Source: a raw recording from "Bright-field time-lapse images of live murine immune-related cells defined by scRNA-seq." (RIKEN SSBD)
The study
Single live mouse cells were filmed in bright field, then isolated by an automated cell picker and profiled by single-cell RNA sequencing, which gave each cell its type. One set covers three cell lines (T cell, leukemia, hematopoietic progenitor), the other primary blood CD4+ T, CD8+ T and B cells.

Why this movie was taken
It is one of many recordings in a collection pairing label-free movies with sequencing-based identity; it was not chosen for any event. It shows one cell assigned to the T cell line, apparently imaged in a mixture of the three lines (inferred from the file name). Nikon Ti2-E, 20x objective, one focal plane, no fluorescent marker; grey level is optical contrast and depends on focus. 30 frames, 1 min apart, 0 to 29 min. Field 32 x 32 µm, enlarged 4x from 100 x 100 pixels (0.08 µm per pixel as shown), so fine detail is interpolated. Fixed contrast; no frames dropped or averaged. The crop appears re-centred on the cell, so travel cannot be read. No treatment or control is recorded; medium, temperature and substrate are unknown.

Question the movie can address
How do the cell's outline, size, surface and internal bright-field texture behave over 29 min, and does anything change?

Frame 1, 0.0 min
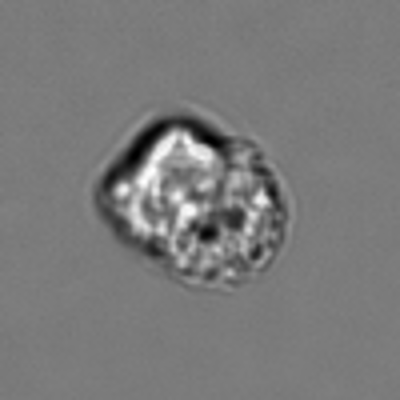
The system is a single cell of a mouse T cell line, filmed with no recorded stimulus. Proliferating lymphoid lines usually have a large nucleus, a thin cytoplasm holding mitochondria, lysosomes and lipid droplets, and an actin-myosin cortex beneath the membrane. The cortex sets the outline: tension rounds the cell, while local actin assembly or cortical weakening lets it spread, ruffle or bleb. The recording asks how stable this architecture is over half an hour. The T-line identity comes from sequencing, not from its look.

At the start the cell is intact, about 15.5 by 12 µm and much larger than a typical resting T cell, as expected for a cycling blast. It is already asymmetric. One side is an angular, smoother dome with a thick, strongly refracting edge, so it is either steeper or lies farther from the focal plane. The opposite side has a thin, scalloped margin and is packed with granules and round bodies, probably vesicles, vacuoles or lipid droplets, two of them large and dark near the centre. This could be front-rear polarity, spreading on the substrate, or a vacuolated, stressed cytoplasm; two pressed-together cells cannot be fully excluded. Tilt alone could make much of the contrast: in another recording from this collection, a cell overlapping its neighbour passed from a thin granular margin to a thick dark-and-bright rim within a minute, probably because its height changed. One frame cannot decide; movement of the margin and granules should help.

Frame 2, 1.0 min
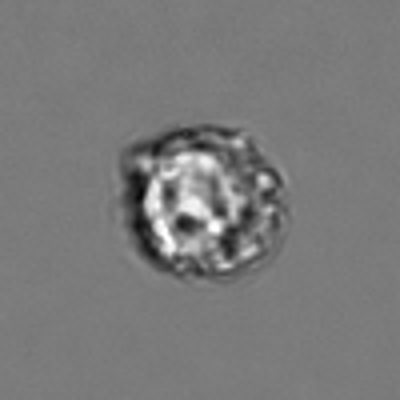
The cell has pulled its outline in within a minute, so its shape is dynamic. The angular dome has given way to a compact, nearly round body about 12-13 µm across, with a small blunt corner left on one flank, and the projected footprint is about 13% smaller. The likeliest process is that actomyosin tension in the cortex retracted the dome as local actin support was lost, which lymphoid cells can do in seconds to minutes. The smaller footprint need not mean volume loss, since the cell could have become taller. A loosely attached cell rolling to show another face is a real alternative, and a focus shift may add to the change.

The interior was rearranged too: the two large dark bodies cannot be matched with confidence, and a bright-rimmed central region now lies inside a granular periphery, possibly the nucleus and surrounding organelles. The outline is single and continuous, but that does not exclude two bodies, because one cell riding over another can share an outline. The thick edge is now confined mainly to one flank; whether this is the same polarity or a new tilt cannot be told yet.

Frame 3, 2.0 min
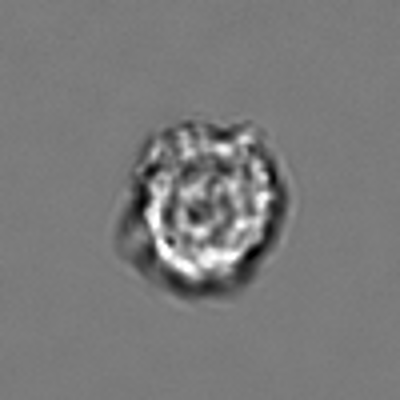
The cell has spread out again, so the contraction of the previous minute has already reversed while its surface is remodelled. The footprint has regained almost all its initial area, measuring about 14.5 by 13 µm. The earlier blunt corner is gone, and a low-contrast, apparently granule-free bulge sits farther round the same flank. This is probably a bleb, where pressure pushes membrane outward past a weakened cortex, or a thin actin-driven ruffle; one frame cannot separate them.

Rolling or turning now looks more plausible. The scalloped, granular sector and the thick edge have both shifted in the same direction around the perimeter, by very roughly 60-110 degrees, as a loosely attached cell turning as a unit would produce. Local retraction and regrowth could mimic this, since no single granule can be followed across the minute.

The bright central region has given way to finer mottling inside a bright rim, which fits organelles around a large nucleus seen from another side, although a focus change could contribute. The intact, sharply refracting edge gives no sign of lysis.

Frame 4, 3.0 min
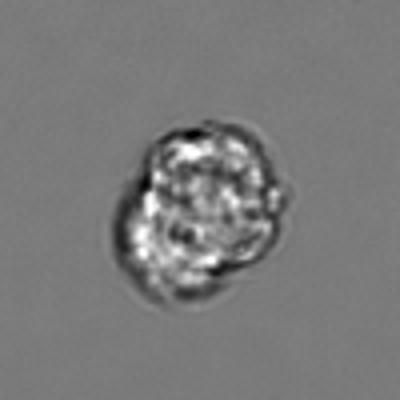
The cell has turned its pale side bulge into a broad, granule-bearing lobe, so cytoplasm has probably flowed into it. The lobe lies on the same flank as the earlier clear bulge but is wider, and bright granular texture now reaches close to its edge. Shallow indentations on both flanks separate it from the main body, and the long axis is about 15 µm. A bleb that fills as cortical tension drives cytoplasm past a weak spot would explain this; so would an actin-driven protrusion that organelles then enter. An overlapping lobe coming into focus could look similar.

Continued turning of the whole cell is less supported over this minute, because the bulge stayed on its flank. Elsewhere, the scalloped margin has become smoother, and a knob about 1-1.5 µm across stands out on the opposite flank, probably a small bleb or surface fold. The indentations are shallow and unequal, so they are weak evidence for division. The outline is still continuous.

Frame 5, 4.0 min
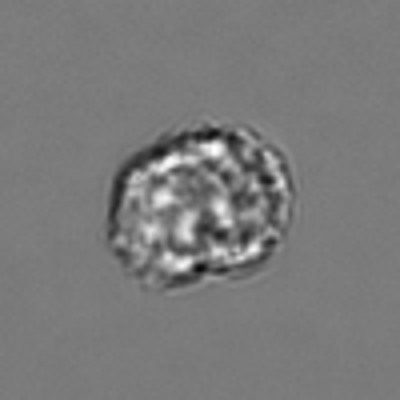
The cell has merged its lobe into a broad oval by filling in the waist, not by withdrawing the tip. The indentation on one flank has become a smooth, strongly refracting arc and only a shallow notch remains on the other, yet the lobe still reaches about 7.5 µm from the cell centre and the footprint is unchanged, about 15.5 by 12.5 µm. Cytoplasm and cortex have therefore probably been redistributed so that the main body widened to take in the lobe. In other cells a bleb is typically pulled back over 1-2 min as cortex rebuilds beneath its membrane (PMC4632591), so a bulge that has kept its reach for two frames is either slow to retract or no longer a simple bleb. The cell tilting would look similar. Losing one side of the waist further weakens the case for division.

The cortex is still uneven. The lobe's outer corner has become faint and ragged, and on the opposite flank the small knob is no longer distinct; a thin, scalloped margin there probably represents new ruffles or shallow blebs. A smoother central patch edged by an arc may be part of the nucleus, but the granules have rearranged too much to follow.

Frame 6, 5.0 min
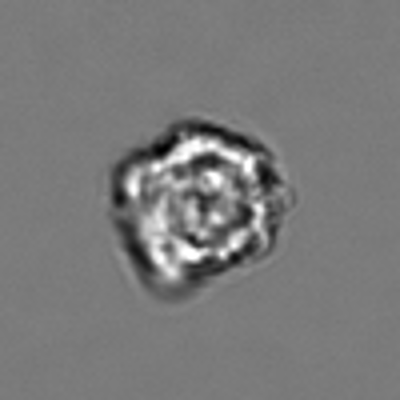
The cell has reshaped from a smooth oval into an angular body with several blunt corners, probably because its cortex is pulling in and giving way at different places. The ragged corner of the old lobe has become a thicker projection containing bright, granular material. A second corner now stands out farther along that side, with a shallow indentation between them. Local contraction pushing cytoplasm into weaker sectors would explain this, as would renewed actin-driven protrusion; turning of an irregular cell could also contribute. That flank has now projected for about three minutes.

The opposite margin carries a faint, thin-walled bulge 1-2 µm across, probably a small bleb. The footprint, about 15 by 13 µm, shows no net shrinkage. A strongly refracting rim now follows much of the perimeter around a mottled centre, perhaps the nucleus with organelles over it. The cell may have become taller, but a focus change could produce the same ring.

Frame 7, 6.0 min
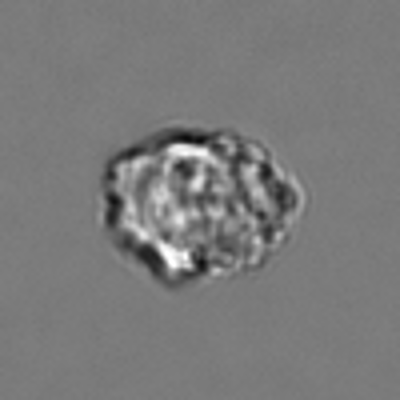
The cell is extending one side while the other keeps its thick edge. The margin that carried a single faint bleb at 5.0 min has become a broad, scalloped sector of small rounded outlines, roughly 1-2 µm each, pushing the cell to about 16.5 µm long and 13 µm across with no change in footprint. Cortical support may have weakened over that whole sector, letting several blebs form and cytoplasm move in behind them. Actin-driven ruffling or spreading on the substrate would look similar, and so would that side simply tilting closer to the focal plane, where fine surface relief comes into view.

The old lobe's projection has drawn in on the opposite flank, leaving a short, strongly refracting corner, so contraction there may be helping to push cytoplasm across. The refracting rim has broken up over the scalloped sector, exposing granular texture; local thinning would fit, but tilt explains it equally well. This two-sided layout resembles the first frame, which could mean a recurring polarity or a turning cell showing this face again.

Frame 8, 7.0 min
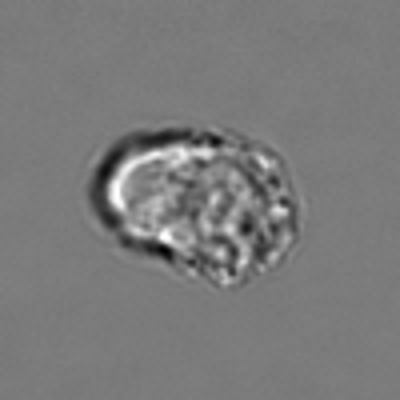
The cell has kept its two-sided layout and stretched along it, to about 17 by 12 µm, the longest so far, with no gain in footprint. Its thick end has smoothed from several blunt corners into a rounded dome with one continuous refracting edge, and the cytoplasm just beneath is now finer and poorer in granules. The coarse granules and round bodies lie mostly toward the scalloped end. Cortical tension may have evened out around the dome, or internal pressure may have pushed it outward. The nucleus could sit there and exclude organelles, but no nuclear boundary is clear.

The opposite margin remains thin and scalloped, with a curved line about 2 µm inside it that may mark where the thick body meets a shallow skirt of blebs or ruffles. The old refracting corner has drawn in, while a granular corner now stands out farther toward the scalloped end. Lengthening with matching narrowing means redistribution, not spreading. Crawling lymphocytes can polarise like this, but tilt remains possible and travel cannot be read.

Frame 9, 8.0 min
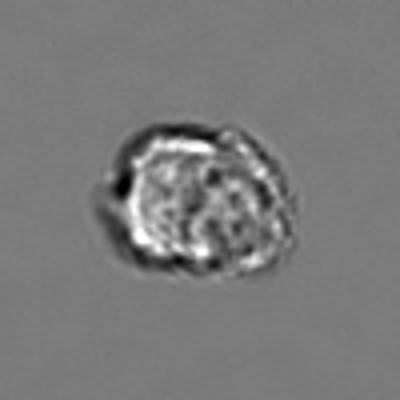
The cell has partly lost its smooth dome, so the two-sided layout has weakened. The thick, refracting edge has flattened into angular segments and moved inward by about 1.5-2 µm at the tip, leaving a faint, granule-free flap outside it. The flap could be a thin remnant left as the cortex contracted, or a new bleb or ruffle pushing out from that edge; one frame cannot tell.

The granular corner near the other end has drawn in too, and the scalloped margin is smoother, with a small round knob, probably a bleb, where it meets the thick edge. The main body is about 14 by 12 µm, but with the flap the cell is about 16 µm long and its footprint is unchanged. This fits the cortex retracting beneath membrane that stayed out at the tip better than contraction of the whole cell. Mottled texture now reaches beneath the former dome, weakening the idea that a nucleus there excluded organelles, although overlying granules, turning or a focus shift could also explain it.

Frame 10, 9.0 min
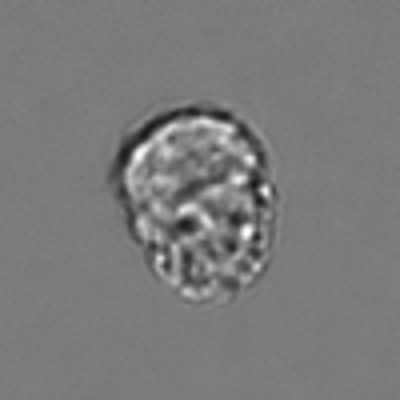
The cell has kept its two-sided organisation but swung it around, with the smooth dome and the granular end both displaced the same way round the perimeter; the long axis and thick edge have moved by about 40-55 degrees. A loosely attached cell turning as a unit would do this. Cortical contraction on one side with relaxation on another could also repolarise it within a minute, and the interior has rearranged too much to decide.

The angular edge has relaxed into a rounded dome, and the flap is now at most a faint trace, probably reabsorbed or turned out of view. The body is about 15.5 µm by 12.5 µm, narrowing toward the granular end, where dark round bodies crowd beneath a thin, beaded margin. A dark curved band separates them from finer texture under the dome, reviving the idea of a nucleus there, although a surface fold would look similar.

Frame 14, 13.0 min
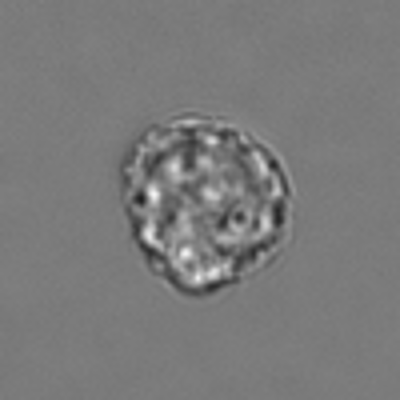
The cell has drawn into a rounder body, about 14 by 13 µm, and lost its smooth dome. The loss was not steady: the dome broke into angular facets with a thin flap by 10.0 min, re-formed on the same flank at 11.0, shrank to a thick refracting corner at 12.0 and is now a thin, scalloped margin. The long axis fell from about 16.5 µm at 11.0 to 14.5 µm now, and the footprint shrank by roughly 4-10% between 11.0 and 12.0. Repeated local contraction and relaxation of the actomyosin cortex would explain this. Because the dome came back on the same flank, continuous rolling is unlikely between 9.0 and 11.0 min, though the final change could include a turn, tilt or change of height, since the thick edge now borders only about a quarter of the cell.

The granular end has narrowed into a blunt, bright-filled projection with a strong edge, perhaps cytoplasm squeezed there by contraction. A dark-cored round body beside it seems to persist from 12.0 min, probably a vacuole or lipid droplet. The curved band from 9.0 min has gone, so it was weak evidence for a nuclear boundary; an arc around the mottled centre is a new candidate. The outline remains continuous.

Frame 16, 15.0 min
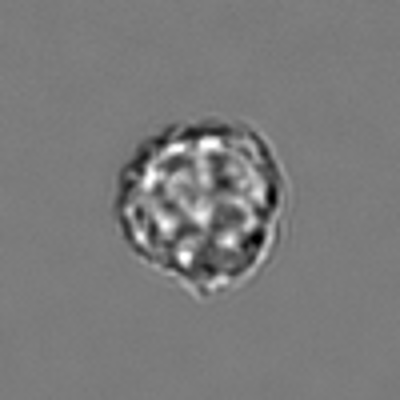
The cell has become compact and nearly round, about 13.5 µm across, without shrinking: its footprint is the same at 13.0, 14.0 and 15.0 min, so the outline was evened out instead of pulled in. At 14.0 min it carried a straight refracting facet and a thin double-edged flap beside it. A minute later both had given way to a curved margin, probably because cortical tension pulled the flap in, although turning or tilt could have hidden it. This repeats the facet-and-flap states seen at 8.0 and 10.0 min, so the cell seems to be fluctuating among recurring shapes.

The two-sided layout has also returned. A thick refracting edge now spans one side, and the blunt projection opposite has drawn in to a pointed tip about 1 µm long on a thin margin. The tip may be a retraction remnant, a membrane fold or a small adhesion resisting the pull. The dark-cored body probably persisted to 14.0 min but is no longer identifiable. Coarser, stronger internal contrast and the new thick edge fit a taller or tilted cell, but a focus change could do the same. The candidate nuclear arc remains unconfirmed.

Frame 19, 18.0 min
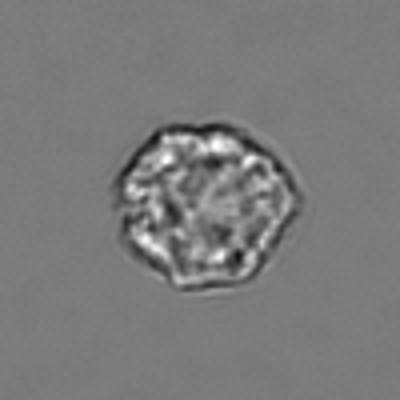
The cell has relaxed from its compact state into a faceted body about 15 by 13.5 µm, with roughly 8-10% more footprint, mainly by pushing out a blunt corner on the flank next to the pointed tip. That corner emerged by 17.0 and sharpened by 18.0, reaching about 1-1.5 µm farther from the centre than at 15.0. The flank that carried the tip was reworked more than enlarged. By 16.0 min a thin, clear crescent stood about 1-1.5 µm outside the thick edge there; at 17.0 it was a ragged, granule-bearing margin, and now it is a straight, refracting facet. A bleb that filled with cytoplasm and then regained a contractile actin cortex would explain this order, although a ruffle being drawn in, successive blebs, or tilt could mimic it. The 15.0 min tip may have been the edge of this protrusion.

Straight edges between corners suggest cortical tension, possibly held by small adhesions. Opposite the reworked flank, the thick edge stayed in place from 15.0 to 18.0 min, which argues against a large roll. A finer-textured centre ringed by coarse granules, seen at 16.0 and again now, modestly favours a central nucleus. The coarse contrast of 15.0 vanished within a minute, so height or focus probably contributed.

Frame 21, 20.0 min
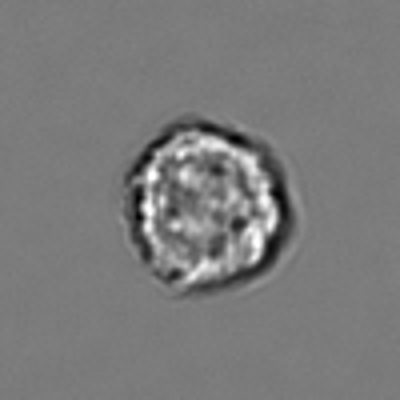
The cell has rounded up again without shrinking, with its cortex probably pulling the corners into a more evenly tensioned shell about 14.5 by 13.5 µm. At 19.0 min the straight facet gave way to a thin, frayed double edge near its end, while two corners stood on the neighbouring flank. By 20.0 those corners had merged into a smooth arc, leaving one thin-edged corner beside the old facet. The roundness recalls 1.0 and 15.0 min, but the footprint is as large as in the first frame, so this is redistribution. The two-sided layout has gone: the thick refracting rim, lined by a bright band, now runs around almost the whole perimeter instead of about half. Steeper sides on a taller cell would do this, as would the whole cell moving relative to the focal plane.

A dark round body beneath the old facet probably persists through all three frames, moving inward by about 2 µm and slightly around the cell. It may be a vacuole or lipid droplet carried by cytoplasmic flow; a modest turn or tilt could contribute. The finer centre still seen at 19.0 is now mottled, so the nucleus remains unconfirmed. Nothing suggests lysis or division.

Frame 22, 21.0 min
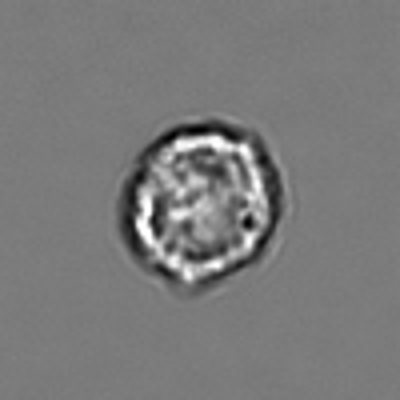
The cell has tightened instead of relaxing, losing about 5% of its footprint and evening out into a body about 13-14 µm across. The flank beside the dark round body has pulled in and flattened, and the bright, lobed texture beneath it has gone, probably because cortical tension pressed a shallow bulge back into the cell. The thin-edged corner has narrowed into a short, blunt tip filled with bright material, much like the tip at 15.0 min. It could be a retraction remnant, a fold or a small adhesion. The thick rim still runs around almost the whole cell, so the state reached at 20.0 min has held.

The dark body probably persists, but now lies about 1.5 µm closer to the nearby margin, because that margin moved inward and the body itself shifted outward relative to the cell centre. This argues against a steady inward flow. A finer-textured region about 5 µm across, partly bordered by dark crescents, has appeared off-centre and may be part of the nucleus. The darker round body and thicker bright rim suggest that height or focus also changed.

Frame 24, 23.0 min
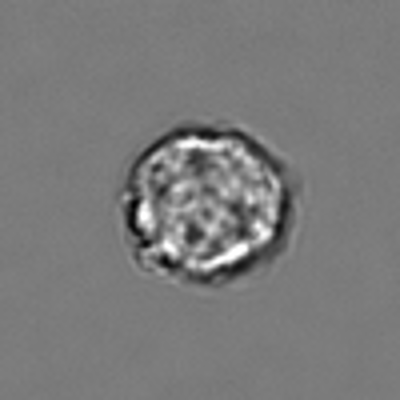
The cell stays compact, about 13 µm across, while its cortex yields at one small site after another. By 22.0 min the bright-filled tip had drawn in, and a thin, low-contrast flap stood about 1.5-2 µm outside the neighbouring flank. By 23.0 only a faint fringe remains there, while a beaded cluster about 2-2.5 µm wide has appeared on the opposite side beside a short, strongly refracting segment. Brief blebs or ruffles, soon pulled back by actomyosin, would explain this. The protrusion sites do not follow a steady path around the cell, so slow rolling alone is unlikely, though a larger turn between frames is possible. The cluster could also be a vesicle or fragment stuck to the surface.

The bright rim has thinned and the interior is more finely mottled, which fits a slight flattening or a focus change. The dark round body can no longer be matched, and the finer-textured region noted at 21.0 min was gone a minute later, so it was weak evidence for a nucleus. The margin is broken up beside the cluster but refracts strongly elsewhere, with no sign of lysis.

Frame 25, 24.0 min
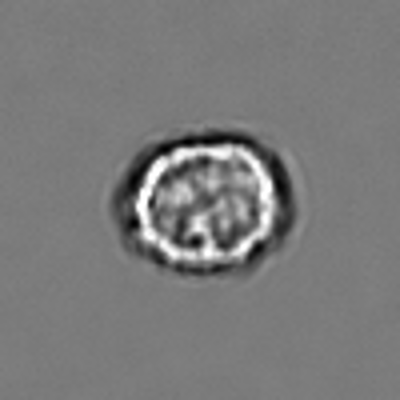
The cell has changed from a nearly round outline to a slightly flattened oval, about 15 by 12 µm, with no change in footprint, so its cortex has drawn in along one axis while giving way along the other. A thick, nearly closed bright ring, about 11 by 9 µm, lies inside a broad dark band that is widest at the two ends. A similar, less even ring was present at 21.0 and 22.0 min and thinned at 23.0, so it has returned instead of forming for the first time. Cortical tension could have heaped the cell body into a taller dome above a shallow skirt. A focus or height shift probably contributes strongly, because the ring sharpened almost all the way round at once and the fine granules blurred into coarse patches.

The beaded cluster has gone, leaving only a faint fringe on that flank. That fits a small bleb or ruffle being reabsorbed and weakens the stuck-fragment idea, although blur could hide it. A dark round body about 1 µm across, with a bright cap, lies near the adjacent margin where a dark patch sat at 23.0 min. It may be the same vacuole or lipid droplet, now more sharply refracting. The ring is too close to the cell edge to identify as a nuclear boundary, and the continuous margin gives no sign of lysis.

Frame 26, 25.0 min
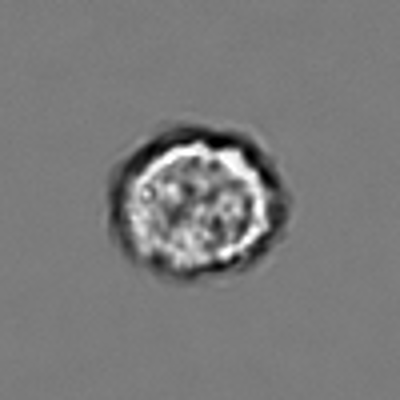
The cell has eased from a flattened oval to a rounder outline, about 14.5 by 12.5 µm, and is starting to differ between its two sides. On one flank the thick bright ring has opened into coarse granular texture that reaches close to the dark margin, although a dark band still surrounds nearly the whole cell. Cortical tension has probably relaxed there, letting the side slope more gently and cytoplasm spread beneath it. The opposite flank keeps a strong edge, now thickened into a wedge beside a small notch and kinked farther round, which suggests uneven contraction or a surface fold. Tilt could also break the ring on one side. The interior pattern has not turned measurably over this minute, so rolling is unlikely.

Fine granules are sharp again, so focus or height probably helped sharpen the ring at 24.0 min. The thick rim itself, in varying strength, has surrounded most of the cell since about 20.0 min. The dark, bright-capped body can no longer be matched. A bright-cored round body about 1 µm across, probably a vesicle or lipid droplet, now lies about 5 µm away near the relaxed flank, too far to assume it is the same one. The continuous margin still gives no sign of lysis.

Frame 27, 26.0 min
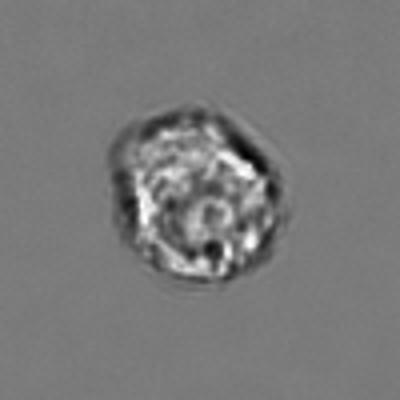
The cell has relaxed from its compact phase into a faceted body about 15.5 by 13.5 µm, with about 7% more footprint, by letting one flank bulge while tightening another. The flank that lost its bright rim at 25.0 min has regained strong edge segments. The neighbouring arc, thick-edged a minute ago, is now a broad, granule-filled lobe with a faint margin, reaching roughly 1 µm farther out. The thick rim that had surrounded most of the cell since about 20.0 min has broken up. Cortical tension has probably shifted around the perimeter, pushing cytoplasm toward the weakened arc; a change of height or tilt could help break the rim. The cell turning by about a quarter would also move the granular sector, but the thick edge beside the lobe stayed near its old position and straightened into a facet, favouring local remodelling.

A dark round body about 1.3 µm across now stands near the tightened margin, probably a vacuole or lipid droplet, but it cannot be matched to earlier ones. A bright ring 2.5-3 µm wide encloses a darker spot near the centre; it could be a vacuole, a nucleolus or overlapping organelles, with focus possibly contributing. It is too small to be the whole nucleus.

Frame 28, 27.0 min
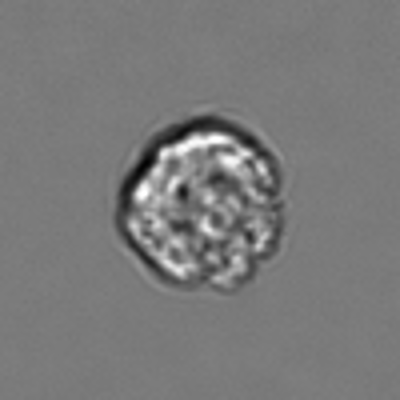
The cell has tightened the flank that bulged a minute ago and is giving way on the opposite side, so its cortical tension has probably shifted across the body again. The faint, granule-filled lobe has drawn in by roughly 1-2 µm beneath a continuous, strongly refracting edge. The far margin, meanwhile, is cut by three narrow notches into rounded lobes about 2-4 µm wide. These contain granular texture, so they are probably blebs that cytoplasm has already entered, although ruffles or surface folds could look similar. With the cell still about 13.5-14.5 µm across, this is mainly redistribution.

The central bright ring with its dark core probably persists, narrowed to about 2-2.5 µm and nearly unmoved relative to the body. That favours local cortical remodelling over a large roll and makes chance overlap of organelles less likely; a vacuole or nucleolus remains possible. The dark round body near the margin is no longer identifiable, and a smaller dark spot elsewhere cannot be matched to it. The notches are shallow and unpaired, so they do not suggest division.

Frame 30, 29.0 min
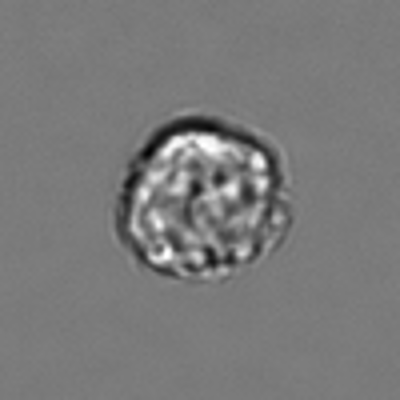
The cell ends the recording as it has behaved throughout, with its cortex holding firm on one side and yielding on others. The thick, refracting dome stays on the same side across these two minutes, arguing against a large roll. By 28.0 min the notched lobes had merged into a broader, frayed granular margin, and a neighbouring flank bulged faintly. By 29.0 that bulge had drawn in behind a firmer edge, leaving a thin fringe and a pale lobe standing about 1.5-2 µm outside the body on the previously notched flank. The lobe is probably a bleb, though a ruffle is possible.

The central bright ring seen at 26.0 and 27.0 min is gone. A smaller dark-cored ring near the margin, perhaps a vacuole, moved about 2.5 µm around the cell in the last minute. The interior pattern and the dome shifted the same way by about 20-30 degrees, so the cell probably turned slightly as a unit.

Over 29 min the cell keeps reshaping, about 14-17 µm long, and it has been rounder since about 13 min. Its footprint stayed within about 15% of the mean and never parted into two outlines, which favours one cell. Neither division nor lysis is seen. One focal plane cannot establish volume, or fully separate cortical remodelling from tilt or focus.

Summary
The cell's outline probably reflects a contest between its actomyosin cortex, which pulls the body round, and local weak spots or actin assembly, which let the margin bulge. At 0 min the cell was two-sided, about 15.5 by 12 µm, with a thick refracting dome opposite a thin granular margin. It rounded to 12-13 µm by 1 min, with a footprint about 13% smaller, and regained that area by 2 min. A lobe pushed out at 2-3 min, merged into the body at 4 min without losing its reach and projected again at 5 min. The cell reached its greatest length, about 17 µm, at 7 min. Facets, flaps and domes then alternated until about 12 min, when it became rounder and slightly smaller. From about 20 to 25 min its thick rim ran around most of the perimeter and the two-sided layout vanished. From 26 min bulging shifted between flanks, and at 29 min a pale lobe stood beside a firm dome. Granules and round bodies rearranged too quickly to follow for more than a few frames. Neither division nor lysis was seen. Turning, tilt and focus probably account for much of the change in edge thickness.

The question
The movie answers this partly. Outline and surface change throughout, and there is one modest lasting change: the cell is clearly elongated in most frames up to 12 min (mean length-to-width about 1.26) and nearly round in most later ones (about 1.12), with brief exceptions such as 24 min. Two other cells of the T line filmed in the same way showed no such shift. Maximum length ranges from about 14 to 17 µm and footprint from about 130 to 157 µm², but volume cannot be judged because height is unseen. Internal texture shifts between coarse and fine within a minute, as at 15-16 and 23-25 min, where focus probably contributes. The thick edge is a weak guide to anatomy: it is dark outside and bright inside here, mostly the reverse in four other recordings, and an overlapping cell in one of those took on this same rim, probably by changing height. One-minute sampling and a single plane leave blebbing, ruffling and turning incompletely separated. The nucleus was never confirmed.

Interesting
1. The cell twice raised a thin, clear bulge that later held granules and then merged or gained a firm edge (2-4 and 16-18 min). This could be a bleb filling and rebuilding its cortex. Confidence is low to moderate: in T cells with reduced Arp3, blebs expand in about 19 s and retract in about 32 s (PMC7028084), so successive frames may show different blebs. Image membrane and F-actin every 1-2 s; a bleb should begin without actin, a ruffle with it. Blebbistatin should suppress blebs.

2. The two-sided layout recurred (0, 6-9, 15-18, 27-29 min), with the thick edge facing roughly the same way each time, and vanished at 20-25 min. The cell could hold a weak polarity or a fixed tilt on the substrate. Confidence is low, because height, and possibly uneven illumination, could produce it. Take focal stacks with nucleus and myosin labelled, and compare ICAM-1 with a non-adhesive coating.

3. The cell was longer before about 12 min and rounder afterwards. It could be settling after handling, losing attachment or fluctuating by chance. Confidence is moderate that it rounded, low for the cause, with one cell. Film many cells for hours with height measurements, and compare fresh with rested cells.

